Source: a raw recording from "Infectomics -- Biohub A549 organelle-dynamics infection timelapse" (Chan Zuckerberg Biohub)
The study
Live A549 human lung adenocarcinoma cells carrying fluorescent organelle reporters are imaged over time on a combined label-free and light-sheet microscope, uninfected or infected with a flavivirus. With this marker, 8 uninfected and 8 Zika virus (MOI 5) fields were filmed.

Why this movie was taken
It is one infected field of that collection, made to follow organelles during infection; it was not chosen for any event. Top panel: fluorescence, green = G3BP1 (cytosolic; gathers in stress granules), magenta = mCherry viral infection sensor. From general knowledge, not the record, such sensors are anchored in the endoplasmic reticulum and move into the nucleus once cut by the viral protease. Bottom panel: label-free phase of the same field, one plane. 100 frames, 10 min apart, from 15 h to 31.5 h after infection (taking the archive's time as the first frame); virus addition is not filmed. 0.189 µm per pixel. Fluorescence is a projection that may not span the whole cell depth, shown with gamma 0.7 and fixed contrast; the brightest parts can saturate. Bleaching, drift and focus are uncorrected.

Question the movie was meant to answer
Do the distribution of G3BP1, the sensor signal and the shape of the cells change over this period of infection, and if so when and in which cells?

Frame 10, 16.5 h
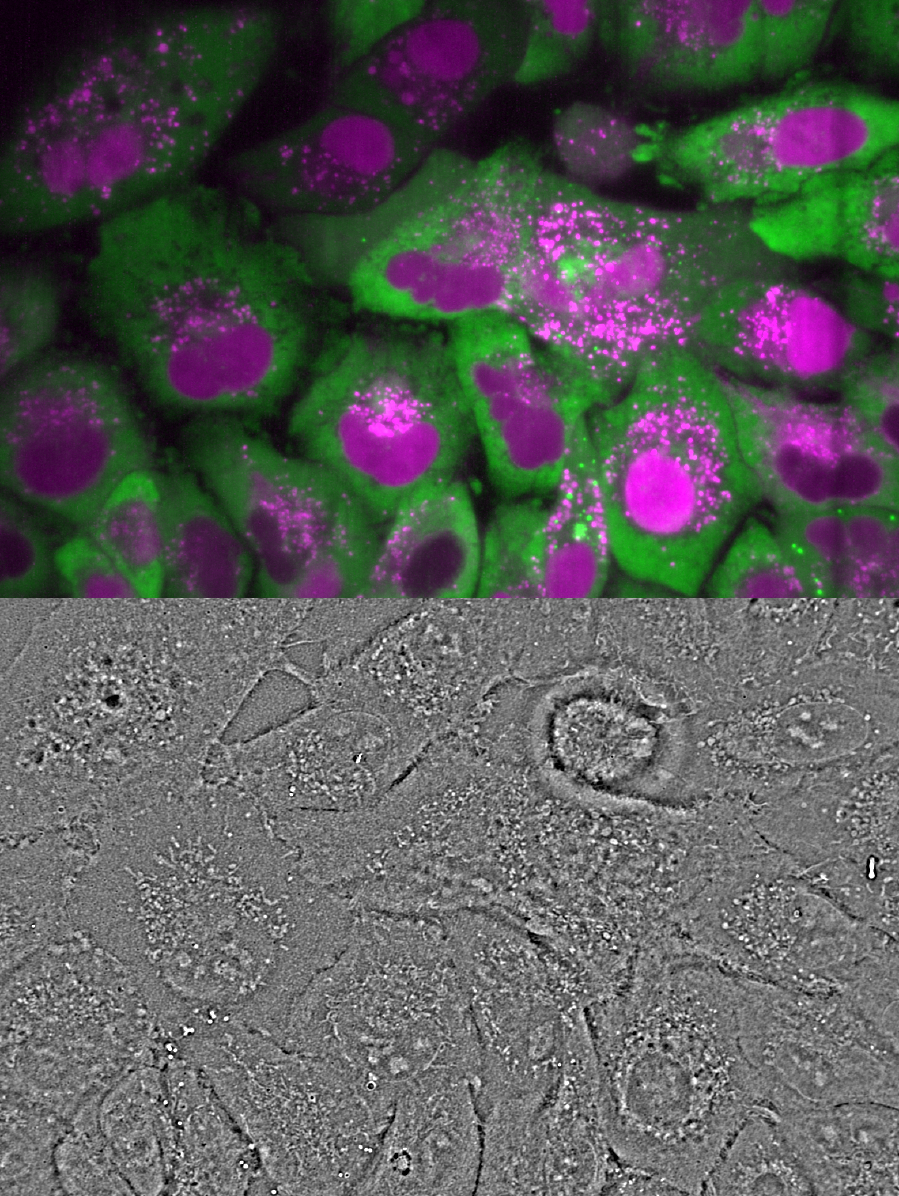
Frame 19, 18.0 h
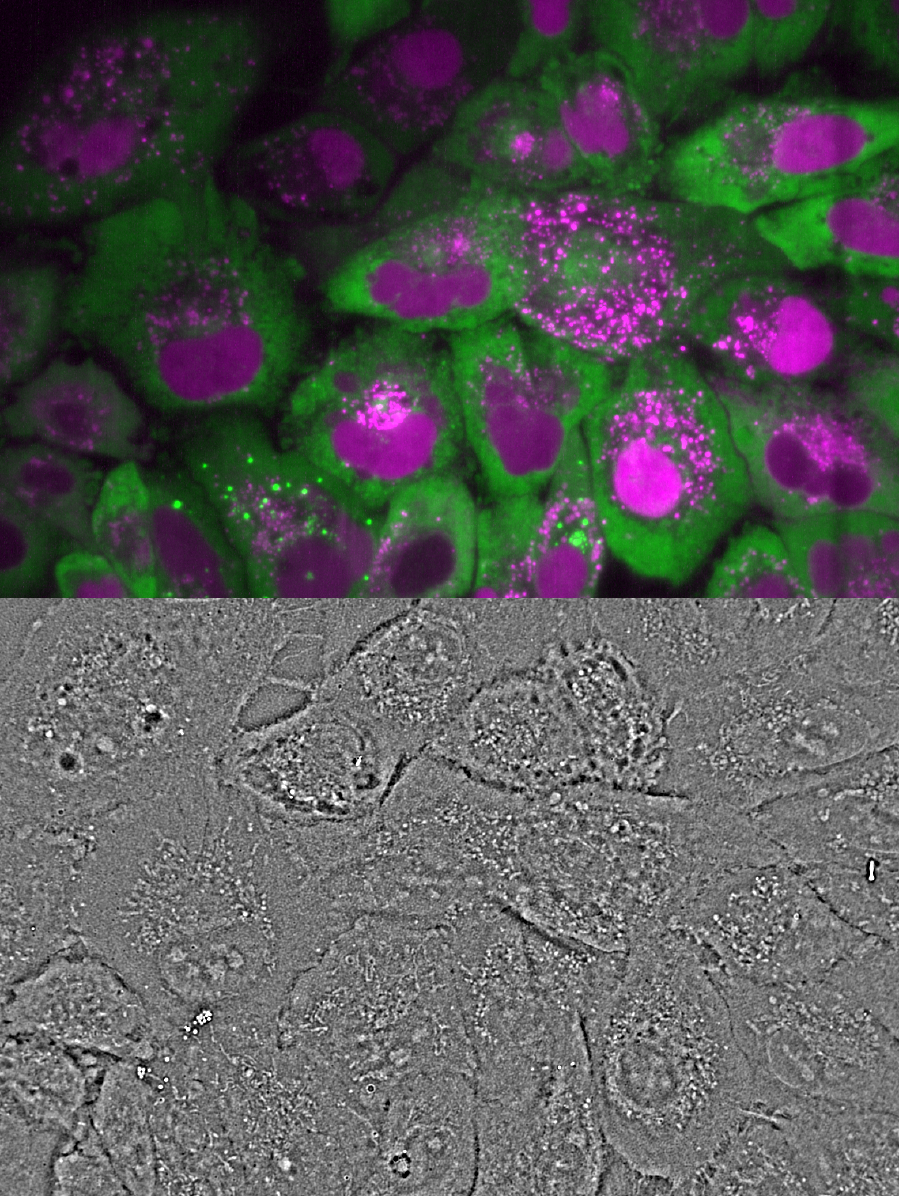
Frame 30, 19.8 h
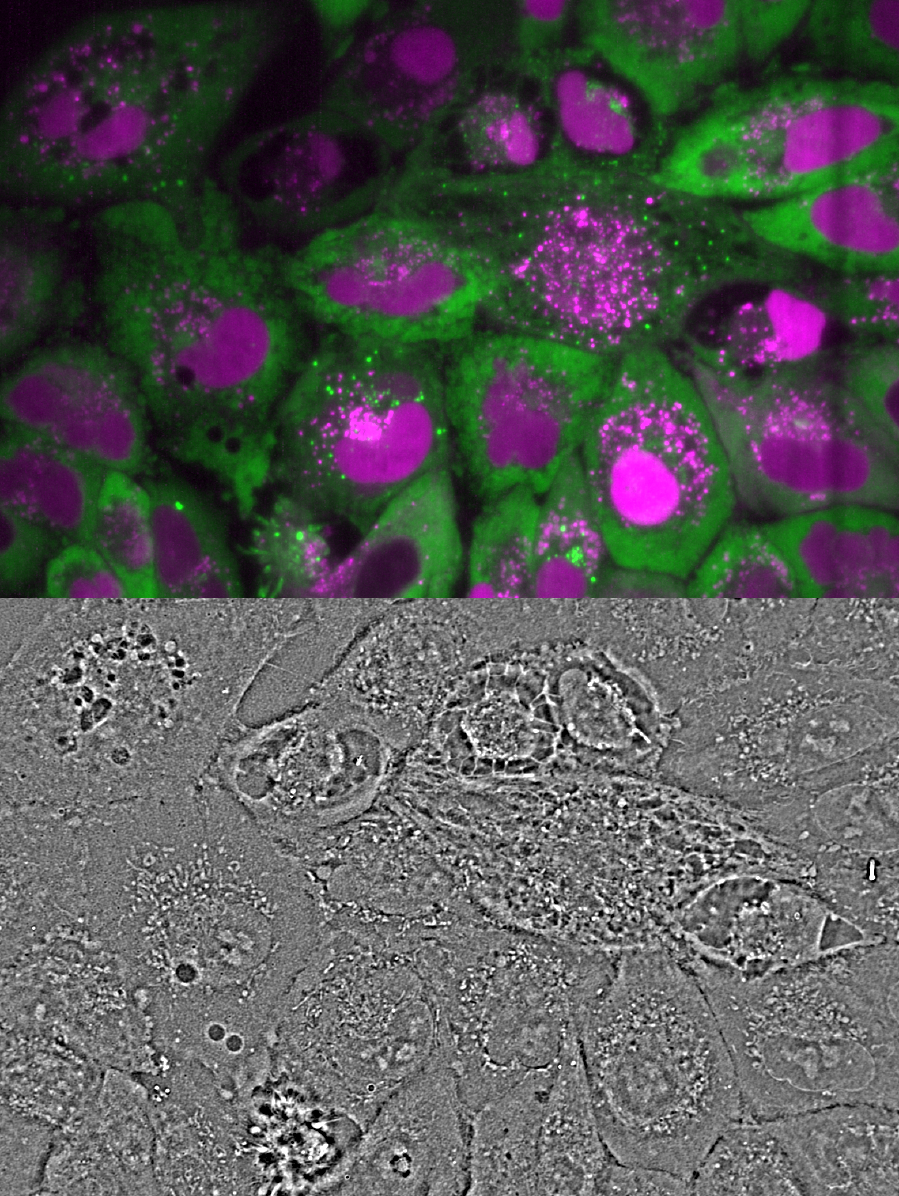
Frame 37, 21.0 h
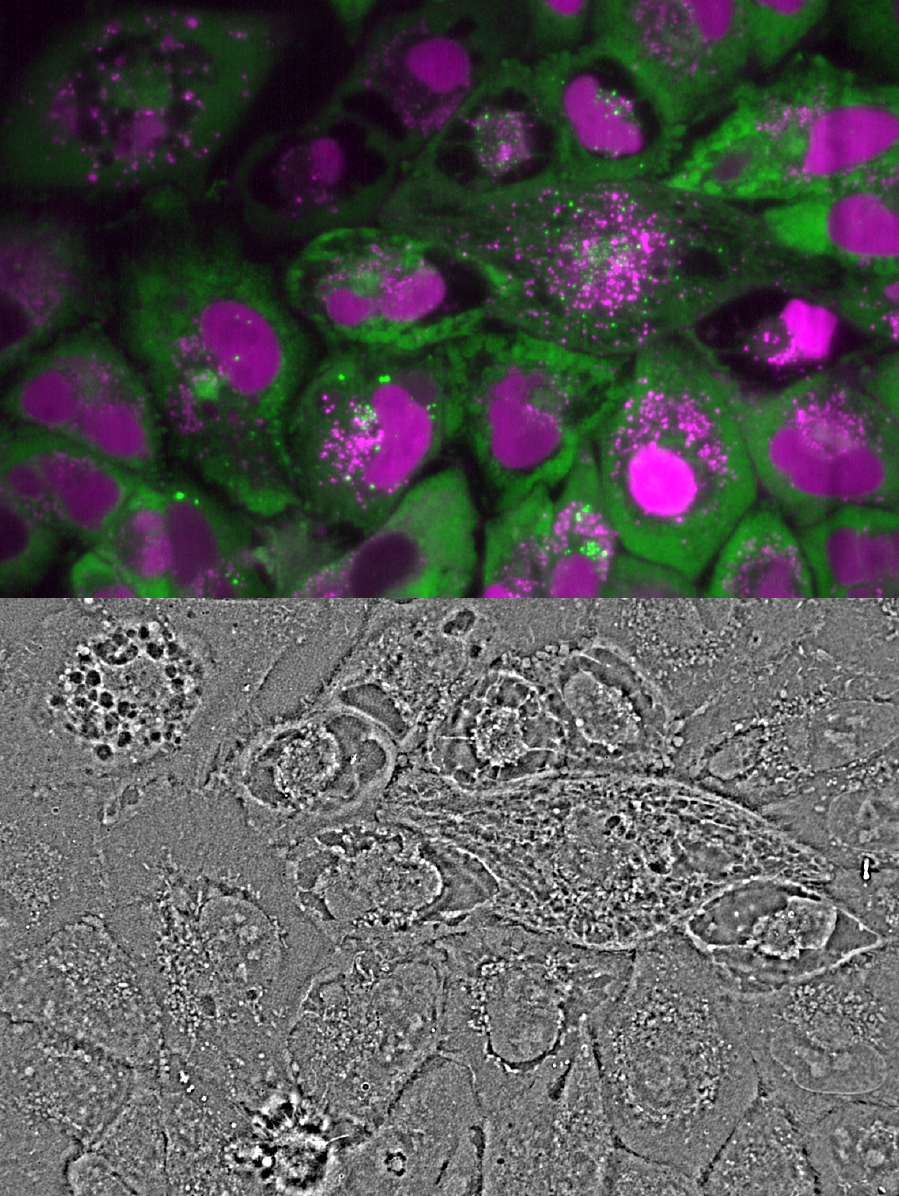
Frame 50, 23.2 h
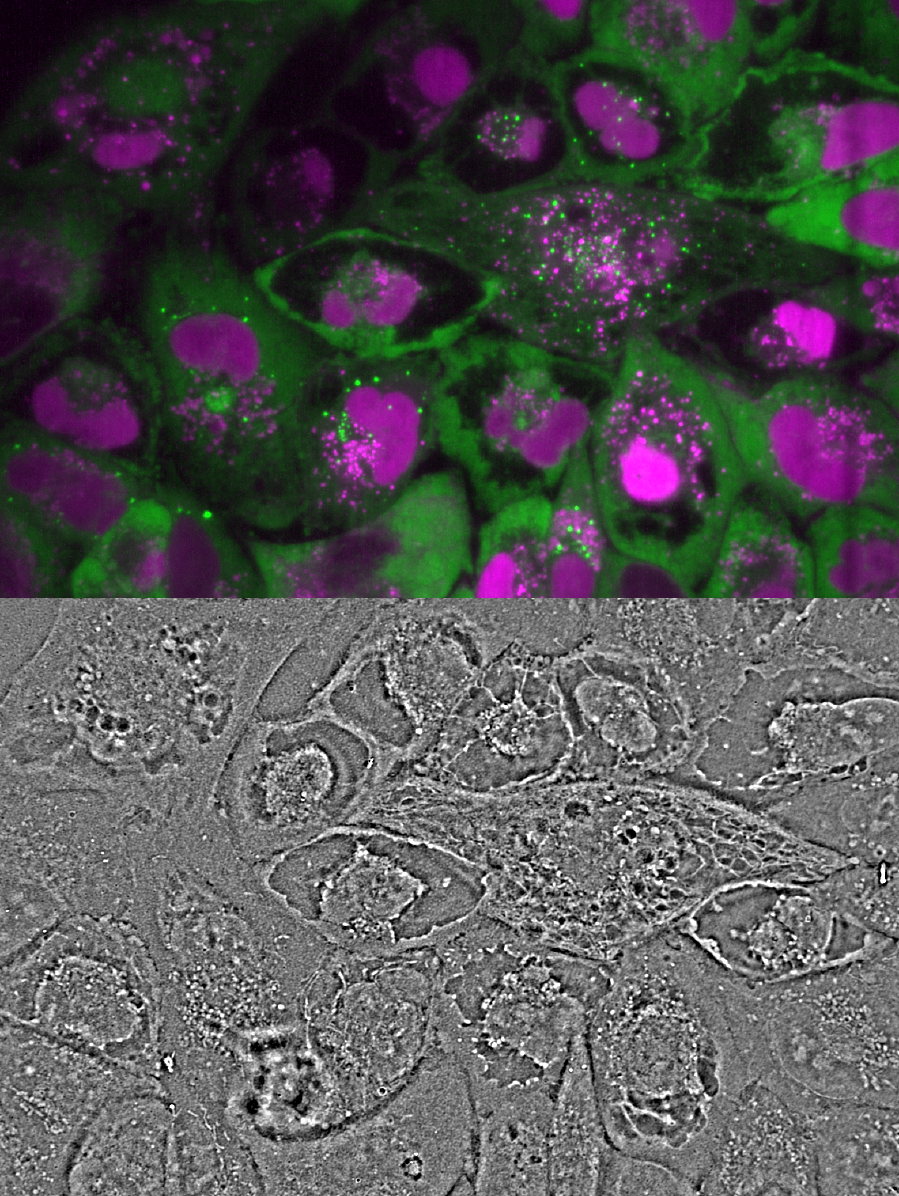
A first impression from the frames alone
A juxtanuclear zone enriched in G3BP1 recurs across cells and is distinct from scattered stress-granule-like foci. Seen: several cells develop a hazy, ring-like or reticulated G3BP1 patch beside the nucleus. It is in the central cell at about 16.5-17.3 h and again at 24.3 h, the spread cell at 19.8-21 h, the left-centre cell at 21-23.3 h, the notch of the lobed nucleus below the central cell at 23.2-24.3 h, and the upper-right cell at 24.8-26 h. It lies among or next to sensor puncta, and the nucleus often curves around it. Established knowledge: flavivirus replication membranes gather beside the nucleus and can indent it, and G3BP1 binds RNA. Inference: G3BP1 may be recruited to, or trapped around, a viral replication or assembly zone, a role separate from stress granules. A Golgi or centrosome region packed with cytosol is the main alternative.

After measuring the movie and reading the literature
A G3BP1-rich zone forms beside infected cells' nuclei
In some cells of Zika-infected wells a hazy or ring-shaped patch rich in the protein G3BP1 appears beside the nucleus; in 5 of 8 measured cells that spot had been poorer in G3BP1 than its surroundings, and the patch may mark the virus's replication compartment, which was not stained here.

The observation holds; its cause cannot be tested here. There is no viral, centrosome or ER stain, no inert cytosolic protein, and no working blind census.

In wells given Zika virus, some cells develop a hazy, ring-like or compact patch enriched in G3BP1 beside the nucleus, often in its concavity. I measured 8 cells picked by eye in three fields. In 5 of 8 the spot was first poorer in G3BP1 than the cytosol around it and then richer; one began neutral, and two were already above 1, so they show a rise or a fading but no reversal. All 8 peaks exceed all 48 uninfected juxtanuclear values (2.1-4.7 against at most 1.72). That comparison favours the claim: the infected values are maxima over many frames, and the controls come from one well at two time points. Six of 48 control sites exceed 1, or 20 of 48 when the brightest nearby point is used. A fourth infected field shows the zone only weakly by eye.

The patch is not always a stress-granule cluster. Two of 8 cells show it almost without granules, three show it before sustained granules, one shows it with few, one shows granules first, and one cannot be ordered. In the central cell and one other, granules later gather in the same place.

Projection and excerpting matter. The projection may not span the cell, and frame 57 (24.3 h) is an abrupt change of plane, so the central cell's sharp appearance then is partly artefact. Undoing the display gamma above an unknown black point can inflate ratios. Where outer cytosol clears (upper-right, lobed-nucleus and other3 C cells), remaining perinuclear cytosol stands out. These could not easily produce the left-centre, other3 A or other2 zones, which persist for an hour or more across many frames in cytosol that looks intact, and red is low where green is high in 5 of 6 profiles.

A Zika replication compartment is my leading inference, at about 55%: published shape, position and timing resemble it. The low signal of the ER-anchored sensor counts somewhat against it. An aggresome-like cluster at the centrosome, reported in infected A549 cells, unresolved stress granules and residual cytosol remain open.

The nearest paper opened, PMC6613768, already reports G3BP1 with Zika dsRNA, NS5 and envelope protein in fixed cells. What may be new, after a limited search, is only the live sequence in single cells. The decisive test is dsRNA and NS3 with an inert cytosolic fluorescent protein, scored blind.

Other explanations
Aggresome or centrosomal aggregate trapping G3BP1 without viral RNA binding, about 15%. For: in Zika-infected A549 cells replication vesicles and ubiquitinated protein cluster at the MTOC in a vimentin cage; low red signal; compact ring in the left-centre cell. Against: the same paper finds the replication vesicles in that structure, so the accounts overlap.
Diffuse or unresolved stress-granule cluster, about 15%. For: granules precede the zone in 1 of 8 cells, both are present early in the central cell, and granules later cluster in the old zone there and in other3 C. Against: 2 of 8 cells show the zone with almost no granules.
Cytosol left between clear spaces, or thickness, focus or projection, about 15%. For: upper-right, lobed-nucleus and other3 C cells lose outer cytosol, which lowers the reference; frames 57-58 change plane; no inert cytosolic marker. Against: left-centre and other2 D zones arise in cytosol that looks intact, as does other3 A's; red is low at the same spot.
Normal Golgi/centrosome region: disfavoured, since uninfected sites are usually poorer in G3BP1, but 6 of 48 (fixed point) exceed 1.

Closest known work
Nearest: PMC6613768 (opened in passages): in Zika-infected fixed cells G3BP1 goes from diffuse to strong colocalisation with dsRNA, some with NS5, and with E. Left as new: only the live single-cell change at one spot and its order relative to granules.
PMC8699624 (opened): juxtanuclear toroidal Zika viroplasm, bean-shaped nucleus, centrosome core. Similar shape; no G3BP1 in the passages read.
PMC13288479 (opened): aggresome-like replication clusters at the MTOC in Zika/WNV-infected A549. Same cell and virus; G3BP1 used as a stress-granule marker in a WNV panel.
PMC10754076 (opened): live formation of perinuclear replication compartments from 16 h with an ER marker; no G3BP1 in the passages read.
PMC5531678 (opened): TIAR gathers in perinuclear foci with Zika RNA and NS1; cites JEV sequestering G3BP1 perinuclearly.
PMC10830107 (opened): stress granules in 10% of Zika-infected A549 cells at 24 h, viral RNA depleted; G3BP1 excluded from the SARS-CoV-2 compartment.
Hou et al. 2017 known only as cited in PMC6613768; not opened.

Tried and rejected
Blob detector and stricter isolated-blob tracker: not specific; they fired on edges, cytosol between nuclei and granules, and in uninfected movies too (at threshold 1.3, infected 550-555 peaks, uninfected 337-350; the tracker gave 129 and 116 tracks in main and other3, its uninfected totals were cut off in the output). Neither is used as a census, so no frequency is given. The whole-field granule count has a background of 38-79 per uninfected field, and infected other2 at frame 25 (51) lies within it; local counts of a few peaks are therefore not meaningful. The low-sharpness flags for early main frames follow a contrast trend, not visible defocus; first frames of other2, other6 and other8 are visibly blurred and were not measured. A search for live G3BP1 imaging in flavivirus infection gave no direct match.

